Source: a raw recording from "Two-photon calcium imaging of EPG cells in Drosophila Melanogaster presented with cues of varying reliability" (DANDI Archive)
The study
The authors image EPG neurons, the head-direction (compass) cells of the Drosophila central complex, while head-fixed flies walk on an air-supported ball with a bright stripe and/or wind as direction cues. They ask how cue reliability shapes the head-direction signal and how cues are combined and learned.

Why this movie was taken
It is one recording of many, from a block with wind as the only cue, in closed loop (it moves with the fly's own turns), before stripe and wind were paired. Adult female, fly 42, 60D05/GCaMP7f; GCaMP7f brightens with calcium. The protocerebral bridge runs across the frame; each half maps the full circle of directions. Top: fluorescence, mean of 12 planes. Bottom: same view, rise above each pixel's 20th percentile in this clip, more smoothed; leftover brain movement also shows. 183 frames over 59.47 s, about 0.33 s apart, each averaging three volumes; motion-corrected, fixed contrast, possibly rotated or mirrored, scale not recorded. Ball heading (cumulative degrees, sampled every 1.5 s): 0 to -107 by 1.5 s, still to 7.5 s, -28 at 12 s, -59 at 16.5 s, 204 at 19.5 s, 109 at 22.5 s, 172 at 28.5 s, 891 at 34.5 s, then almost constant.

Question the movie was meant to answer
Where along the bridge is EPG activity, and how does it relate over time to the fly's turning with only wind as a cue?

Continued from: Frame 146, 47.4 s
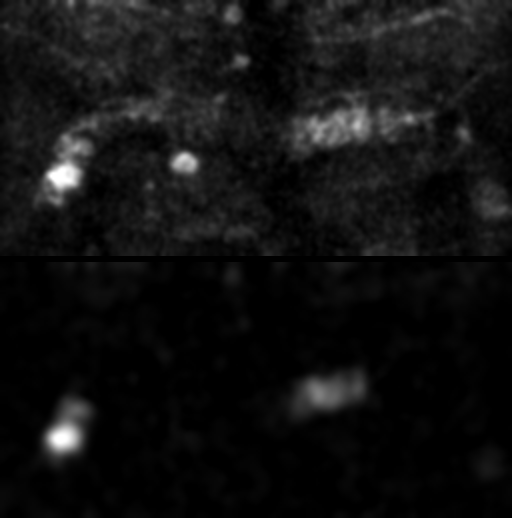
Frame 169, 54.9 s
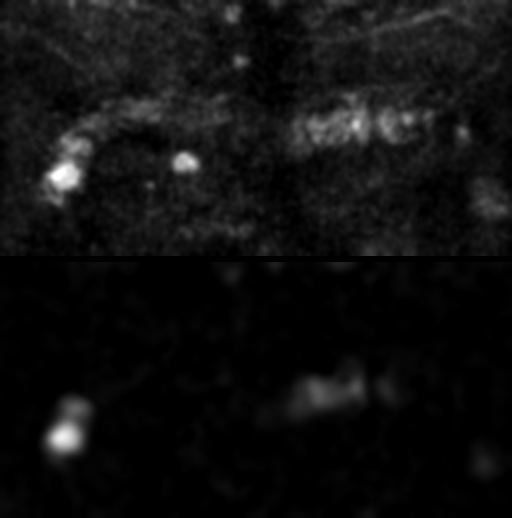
The compass still holds the same heading, now about 20 s after the fly's last large turn. EPG terminals peak in the same glomeruli in both halves, with no progressive shift, so drift stays well below one glomerulus. Recurrent excitation can probably keep the bump in place with little turning input, perhaps helped by steady wind. Since the heading is almost constant, wind anchoring and internal memory predict the same picture, and this stretch cannot tell them apart.

Amplitude falls only slightly: the copy in the opposite half is a little dimmer than at 47.4 s, unevenly, and the dominant outermost glomerulus stays close to the display limit. Waning movement drive or bleaching could explain this. At 54.9 s, faint GCaMP7f signal appears outward of that dimmer copy and at the far outer end of its half. Without a matching shift in the first half, this is more likely fluctuation or slight brain movement than a new rotation.

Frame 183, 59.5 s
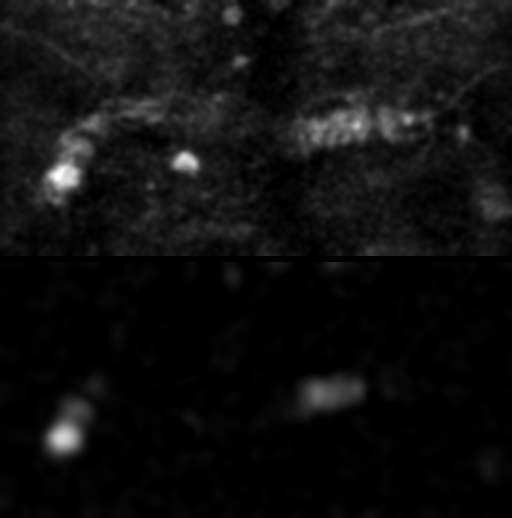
The compass ends the clip holding the heading it reached at about 35 s. After the early settling, the bump has drifted by less than half a glomerulus from 40 s, so it has stayed in about one place for nearly 25 s with almost no turning. EPG terminals keep the same peaks in both halves, and the dominant outermost glomerulus is only slightly dimmer. The outward glow seen at 54.9 s has gone by 55.5 s without any shift in the other half, which supports reading it as fluctuation or slight brain movement. Recurrent excitation, perhaps with steady wind, is probably still sustaining the bump.

Across the recording, one bump per half moved in the direction of every clear turn, including the one near 9.8 s. Size was less faithful: the first 107° turn was matched, but later turns moved the bump only about half as far, down to roughly one circuit for 719°. Its similar position at 204°, 172° and 891° (equivalent to 171°) could reflect wind anchoring, but half-sized integration reaches the same places, and at 567° (equivalent to 207°) the bump was elsewhere. Wind and self-motion moved together here, so this clip cannot fully separate them.

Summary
EPG compass neurons hold heading as one activity bump, copied into each half of the protocerebral bridge. From other work, recurrent excitation sustains it, inhibition confines it, PEN neurons shift it during turns (PMC5440168), and ring neurons tie it to cues such as wind (PMC9477501).

Both copies rotated together during the first turn (0-1.6 s), then settled and dimmed as turning stopped. Between 8.5 and 10.5 s the bump shifted back the other way as heading rose again, then leaned slightly with a small reverse turn (12-16 s). It rotated fast at 17-18.6 s with the 263° turn, held, swung back by about 23 s, and returned by 24.8 s. From 29.4 s it crossed the ends of the map and made about one circuit by 34 s, while the ball recorded 719°. Its flanks cleared by about 38 s. It then held one position to 59.5 s, slowly weakening, so EPG activity persisted about 25 s with little turning, probably through recurrent excitation with or without wind.

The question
Largely answered for direction, partly for size. EPG activity usually forms one localised bump per half, splitting between map ends during wrap-around (30.1 s). Turn direction set shift direction in every clear turn (0-1.6, 8.5-10.5, 17-18.6, 21.2-24.8, 29.4-34 s), and activity nearly stays put when heading is constant, apart from a creep of 25 to 45° after stops. Shift size is less faithful. The first 107° turn was matched, but later the bump moved about 135° for 263°, 43° for 95° and 340° for 719°, roughly half. The bump sits similarly at 204°, 172° and 891° (171°), as wind anchoring would predict, but half-sized integration also brings it there. At 567° (207°), during the fast turn, it sat about 110° from its place at 204°. So wind did not hold a fixed offset throughout. Sparse headings and closed-loop wind prevent separating wind from self-motion fully.

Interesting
1. After the first turn, the bump moved at about half the size of most turns, slow or fast. PEN saturation at high turning speed is therefore not enough to explain it; weak self-motion drive or conflict with an unlearned wind cue are possible. In another clip of this fly with a stripe, the bump moved at least as far as the fly in its largest turn, so half gain is probably not a recording scale error. Confidence is moderate. Full-rate heading with wind on and off would test this.

2. The bump made about one circuit during 719° and ended where it began. Half gain explains this without wind, and a bump locked to wind should have gone round twice, although wind may have helped at the end. Confidence is moderate. Sudden wind rotations in a still fly would show how strongly wind pulls the bump.

3. EPG flanks took about three seconds to clear after turning stopped (35-38 s), mostly slower than glomeruli emptied during rotation. Inhibition may sharpen the bump slowly, or residual drive may linger. Confidence is low. Voltage imaging after abrupt stops, with and without Δ7 silencing, would distinguish them.

